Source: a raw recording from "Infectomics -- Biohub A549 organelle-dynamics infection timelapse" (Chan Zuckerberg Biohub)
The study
Live A549 human lung adenocarcinoma cells were filmed in 3D on the Mantis label-free and light-sheet microscope, either uninfected (well B2) or given dengue virus (B3) or Zika virus (B4), each virus at MOI 5. The collection pairs label-free and fluorescence imaging to follow cell and organelle dynamics over time.

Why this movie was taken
It is one of 81 fields of the Zika well, not selected for any event, and may be uneventful. Left: fluorescence, green = CAAX-mScarlet (plasma membrane), magenta = H2B-IFP (nucleus). Right: label-free phase of the same field, one plane. No channel reports which cells are infected. There are 11 frames, 120 min apart, from 5 to 25 h after infection (taking the archive's 'hours post perturbation' as the first frame); 0.260 µm per pixel. Fluorescence is a projection that may not span the full cell depth, shown at gamma 0.7 with fixed contrast; the brightest parts can saturate. Bleaching, drift and focus are not corrected. Fields of one well can overlap, so they are not independent replicates.

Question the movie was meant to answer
What, if anything, changes in the cells' shape, membranes, nuclei, number and phase texture over this period in the Zika virus condition, compared with the uninfected and dengue wells?

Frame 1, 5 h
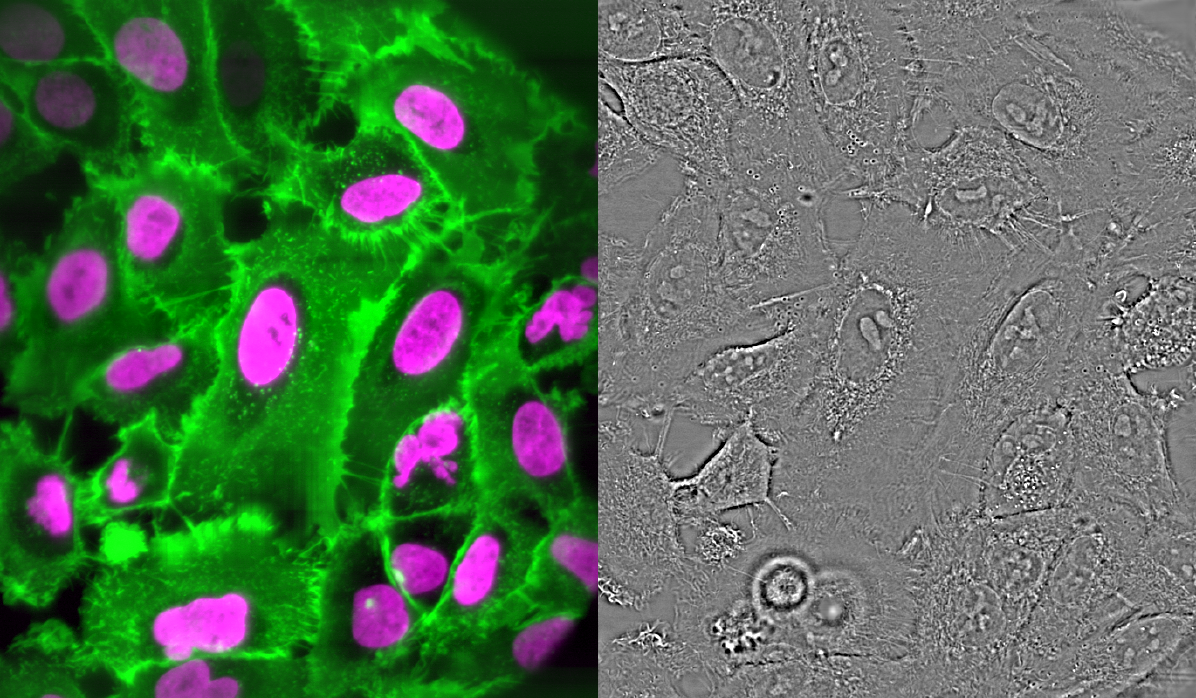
These A549 cells form a loose epithelial sheet. CAAX-mScarlet, a prenylated protein anchored to the inner face of the plasma membrane, outlines the cell borders, while H2B-IFP marks chromatin. Zika virus is known to enter by endocytosis and to replicate on remodelled ER near the nucleus, with progeny leaving through the secretory pathway. Neither marker reports virus or ER, so infection can be inferred only indirectly, from changes in cell shape, nuclei, phase texture or survival.

At 5 h, when flavivirus RNA replication is usually just building, most cells are still spread and adherent. They overlap neighbours with ruffled, spiky margins and hold on through thin fibres, and CAAX puncta around the large central nucleus are probably endosomal membrane. Most nuclei are smooth ovals with clear nucleoli in phase. Two small adjacent nuclei, each with a CAAX-rich spot beside or over it, could be recent daughters.

The sheet is not uniform, though. A cell right of centre and another at the right edge have lobed, partly fragmented chromatin alongside coarse granules in phase. Abnormal division, pre-existing aneuploidy, early death or pressure from cytoplasmic vesicles could all explain this; so early, it cannot be assigned to Zika. A rounded, refractile body low in the field is probably a dying or detached cell.

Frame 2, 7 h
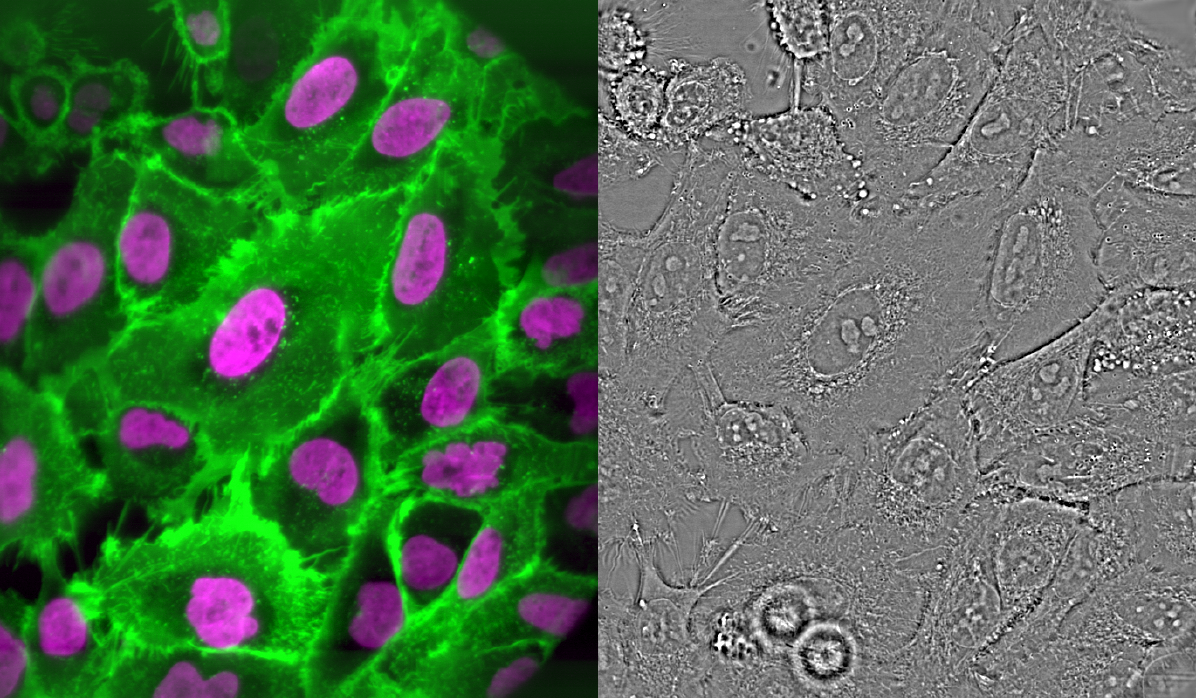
The sheet is mainly rearranging by migration, with contraction confined to the upper left. The large central cell withdraws its lower extension and turns its nucleus while staying flat, with two clear nucleoli. A neighbour now occupies the vacated space, and the cell below drives up a spiky, CAAX-rich protrusion, probably actin-driven ruffling that stacks folded membrane. This is ordinary motility for A549 cells.

At the upper left, cells are smaller, rounder and coarsely granular in phase, one still tethered to its neighbour by a thin strand. Retraction, early toxicity or rounding around division could explain this. The adjacent small pair might be daughters, but no mitosis was captured.

The lobed nuclei on the right apparently persist in spread cells, which makes imminent death less likely there. The two suspected daughters also remain, without their CAAX spots. Two refractile bodies now sit low in the field; the second was already faintly present at 5 h, so it is not clearly a new death. Nothing yet points specifically to Zika.

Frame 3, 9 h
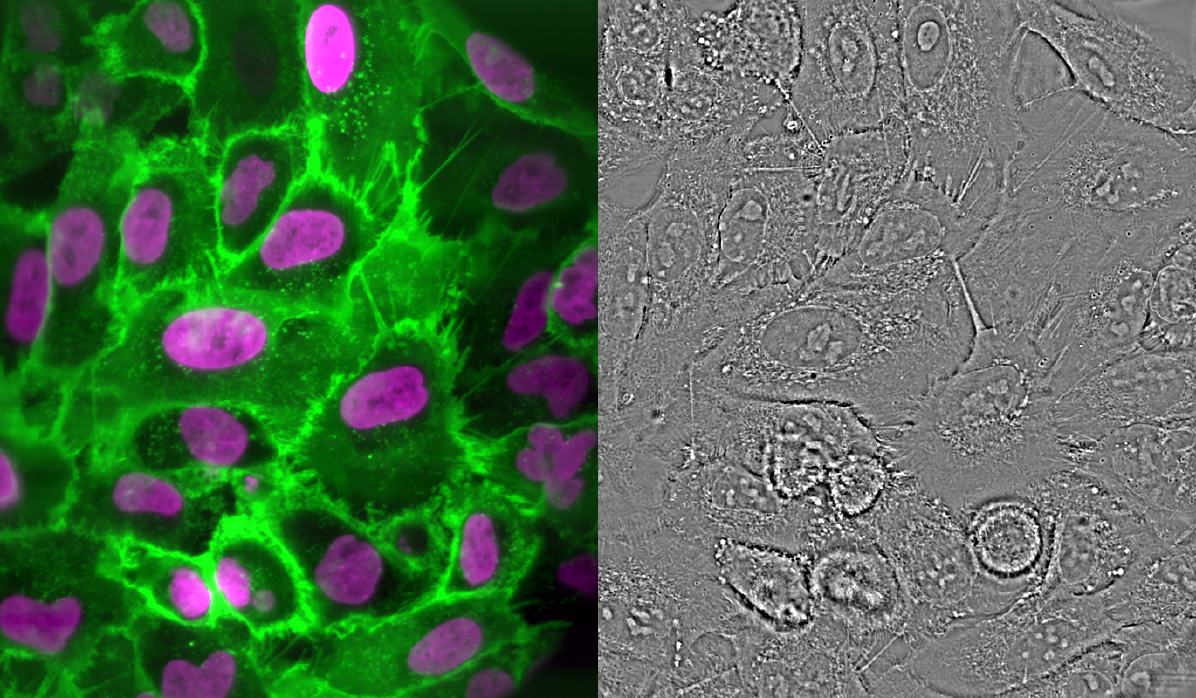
A cell low in the field has probably just divided. Where one large, lobed nucleus sat beneath the CAAX-rich protrusion at 7 h, two small, H2B-bright nuclei now lie in adjoining, raised cells, with CAAX concentrated at their shared border, as expected of daughters before they flatten. Mitosis itself fell between frames, so parentage is inferred. A small H2B-positive body beside one nucleus could be a micronucleus from a mis-segregated chromosome, plausible in aneuploid A549 cells, though debris is possible.

To the right, another cell has rounded into a sphere about 18 µm across. It stands where one of the two small neighbouring nuclei lay at 7 h, and only H2B specks remain there, so the nucleus has either risen out of the projection, as in mitotic rounding, or been lost through death. A refractile pair above the daughters also holds only H2B specks; these are more likely dead cells or apoptotic bodies, perhaps the earlier pair displaced.

The upper-left cells look flatter, favouring reversible rounding over early toxicity. Elsewhere the sheet keeps rearranging: the large central cell turns its nucleus again, and a spiky-edged neighbour now lies against it. Growth and motility continue, with nothing specifically viral.

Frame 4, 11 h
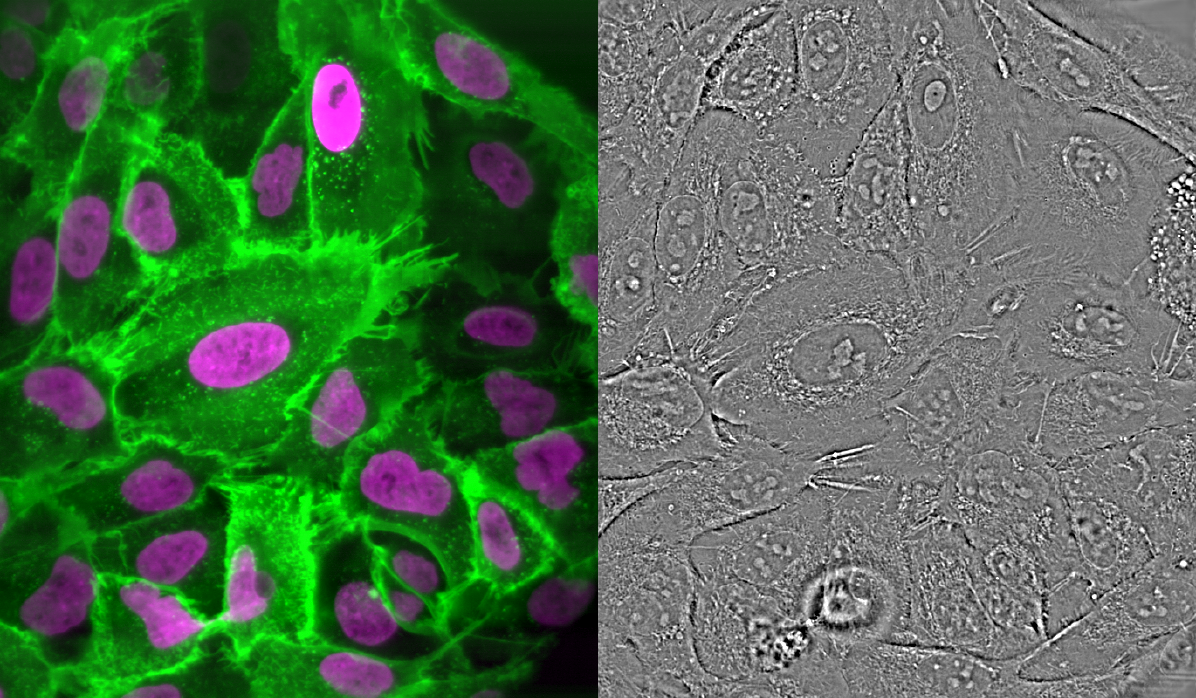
The division low in the field has left its daughters tied together by chromatin. Their nuclei are drawn out to points that meet in a thin H2B-positive thread, running through the narrow CAAX-lined neck between the cells. This is a chromatin bridge, DNA that failed to separate at anaphase, and it confirms that the two cells are sisters. In other human cells such a bridge delays abscission, the final cut between daughters (PMC8699595). The small H2B body persists beside the right nucleus, which favours a micronucleus from the same faulty segregation, although a refractile body overlies this area in phase.

The cell that rounded to the right by 9 h has probably divided too: its sphere is gone, and two small, flat nuclei with CAAX-lined borders occupy the site. Respreading or crowding by neighbours is less likely.

The large central cell extends a spiky, ruffled front toward the upper right, consistent with actin-driven migration, while its neighbours reposition. The upper-left cells have spread, strengthening reversible rounding. One cell at the right edge is packed with refractile vesicles, as a cell there already was at 5 and 7 h; stress, lipid storage or infection could explain it.

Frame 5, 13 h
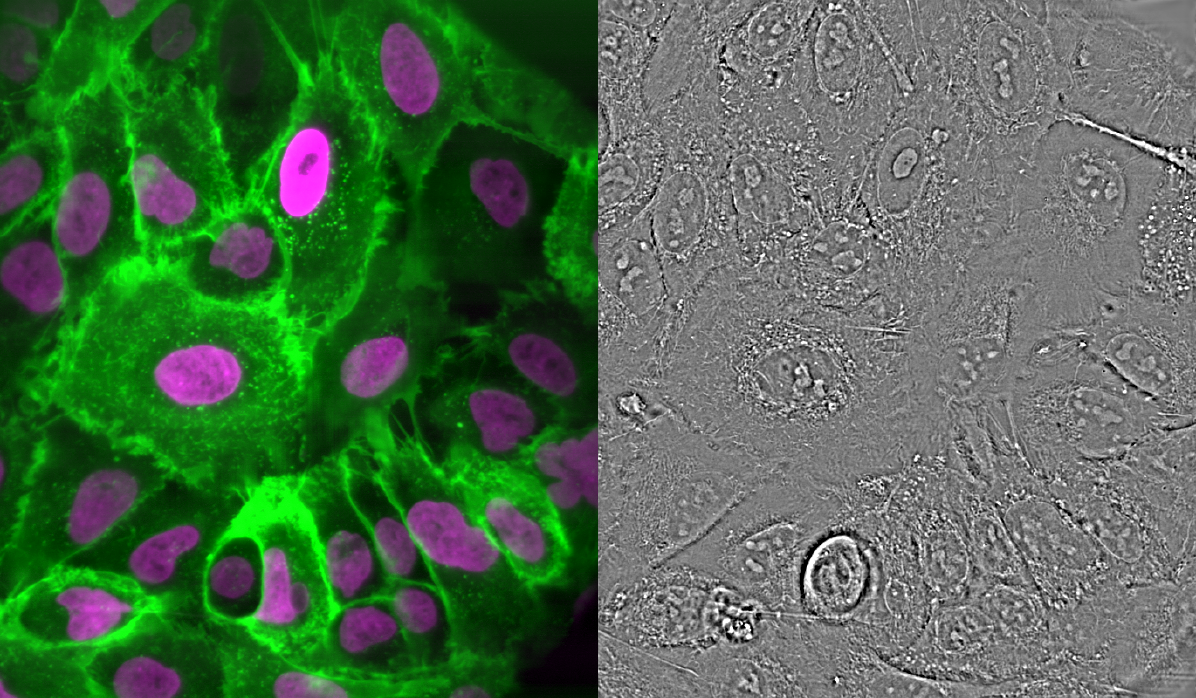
The sister cells low in the field have moved apart but remain joined by their chromatin bridge, now stretched into a straight H2B thread about 30 µm long. The right sister still carries the small H2B body, so a mis-segregated chromosome remains the best explanation for both.

The same right-hand sister may be holding another cell inside it or pressed into it. It has piled CAAX-rich membrane above a sharply bounded, CAAX-poor hollow, which coincides with the smooth refractile body in phase and contains a small round nucleus. The sister's own nucleus is narrow and lies beside the hollow, as if displaced. Entosis or uptake of a dying cell would explain this, but a rounded cell indenting its surface from above would look similar.

The large central cell has reversed: it lost its upper-right front and spread toward the left, while the lobed-nucleus cell and its strongly H2B-positive neighbour moved down against it. To the lower right, four nuclei lie where I saw two small ones and a larger one, through division or crowding. The vesicle-filled cell at the right edge looks less densely refractile, arguing against progressive death. No field-wide cytopathic change is visible.

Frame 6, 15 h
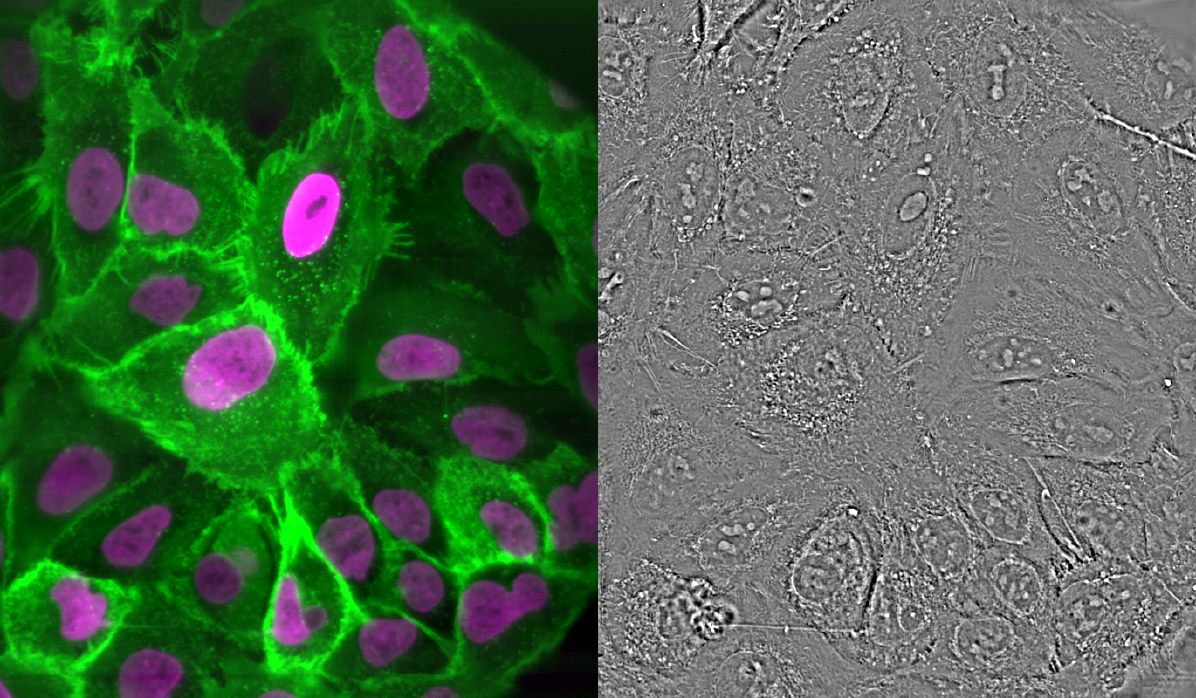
The low-lying cell I suspected was engulfed is now separate. The small round nucleus sits in a flattened cell of its own, which has lost most of its refractile rim in phase. The sister beside it has drawn into a narrow, CAAX-rich wedge; it still carries the small H2B body and, through a faint H2B thread now nearly 40 µm long, the chromatin bridge to its partner. This weakens my entosis and corpse-uptake readings: a living, rounded cell pressed into its neighbour and then respreading fits better, though escape after engulfment is possible.

The large central cell retracts its broad left side into a compact triangle, carrying its nucleus up and to the right. Granules crowd around the nucleus and obscure its nucleoli, probably because the cell has thickened; preparation for division or a viral effect cannot be excluded. The lobed-nucleus neighbour spreads into the vacated space, so its lobes do not signal imminent death.

At the lower left, the other sister, also with a lobed nucleus, contracts beside a larger refractile cluster, possibly blebs or adherent debris. Most other cells remain spread, without general cytopathic change.

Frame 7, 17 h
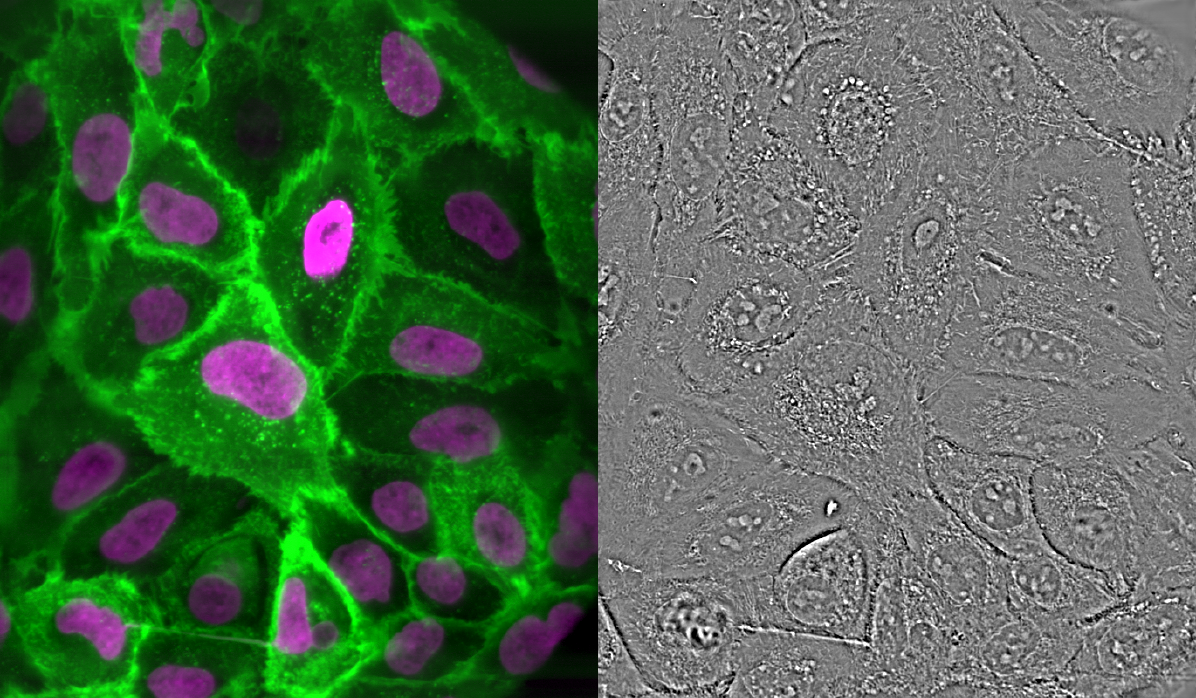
The large central cell is still in interphase, which makes imminent division less likely: its chromatin is not condensed and the cell remains spread. Its nucleus has changed from oval to bean-shaped, with CAAX puncta clustered beside the indentation. An endosome- and Golgi-rich centre pressing on the envelope could explain this. In Zika-infected A549 cells, replication vesicles often gather on one side of the nucleus by 24 h, inside a cytoskeletal cage (PMC13288479), and such a mass could press on the envelope too, but ordinary reshaping during migration would look similar.

Above it, one neighbour's nucleus becomes rounder and scalloped, and in phase refractile granules ring this nucleus and another near the top. These could be lipid droplets, lysosomes or swollen vesicles, so infection is possible but not shown.

The lower-left cell spreads again around a smaller refractile cluster that sits by its curved nucleus, weakening progressive death. A taut H2B-positive thread still joins it to its sister, which keeps the small H2B body, while the cell I thought had flattened again shows a steep, refractile edge. The sheet remains intact, without widespread loss of cells.

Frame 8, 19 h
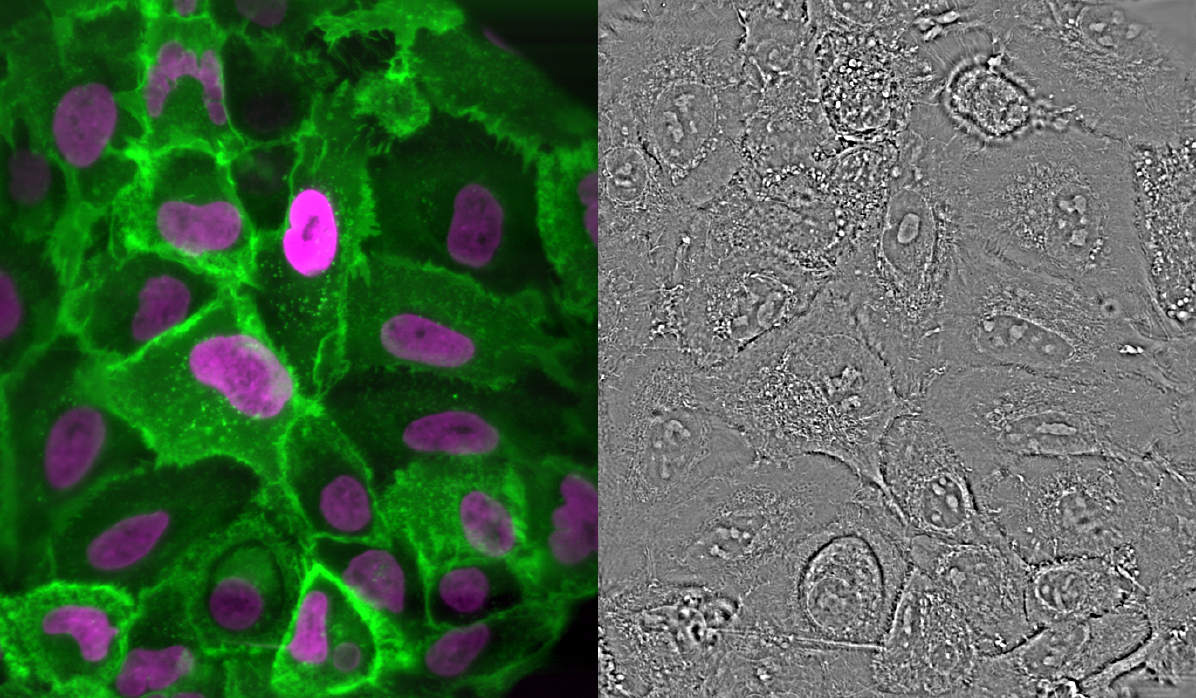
One cell at the upper right has lost its grip and rounded up, the clearest change so far. At 17 h it was flat with an oval nucleus. Now a compact, granular body about 17 µm across sits there in phase, amid CAAX-positive strands that are probably retraction fibres. No H2B signal accompanies it, but its nucleus may have risen out of the projection, so mitotic rounding and death with detachment both remain possible.

Beside it, the cell with granule-ringed nucleus has contracted and filled with refractile vesicles, as the right-edge cell has. In other cell types, Zika causes ER-derived vacuolation, but lipid or lysosomal storage could look alike.

The central cell pulls in its lower extension and a neighbour moves into the space; its nucleus stays bean-shaped without collapsing. The strongly H2B-positive nucleus above is now notched too.

Low in the field, the respread cell again shows a complete refractile rim, so 15 h may have dismissed cell-in-cell entry too soon; simple re-rounding is equally plausible.

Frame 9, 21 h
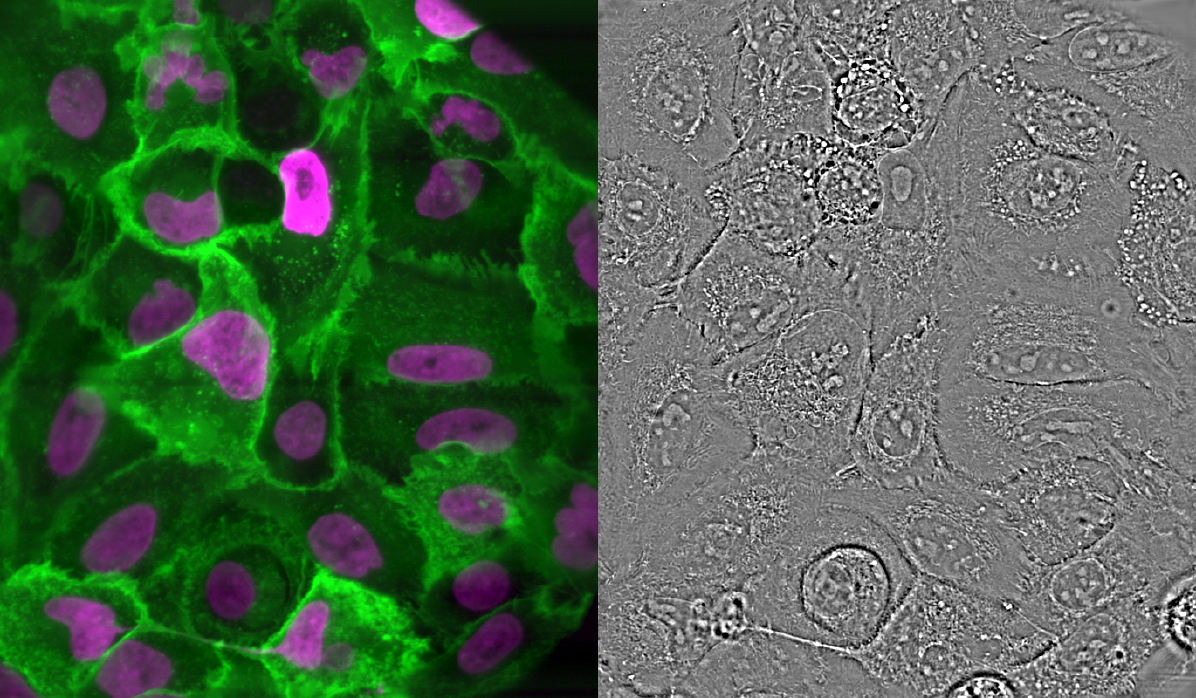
The cell that rounded up at the upper right probably divided rather than died. Its compact body is gone, and two irregular, lobed nuclei now lie in spread cells on either side of its former site, as expected of daughters still reshaping their nuclei after mitosis. No spindle or cleavage was captured, so neighbours moving in remain possible.

Beside the strongly H2B-positive cell, two cells with little H2B or CAAX signal have drawn into rounded, vesicle-ringed bodies. Both were already faintly present; the lower one has newly become compact. The bright nucleus is hollowed exactly where this body presses, so crowding explains its deformation without a viral cage. The rounding itself could reflect stress, early death or infection.

The central cell's nucleus changes from bean-shaped to triangular as the cell narrows, still uncondensed. The low, rimmed cell stays round, keeping cell-in-cell entry possible. Refractile bodies newly appear at the bottom and right edges, perhaps rounded or dying cells, but most of the sheet remains spread.

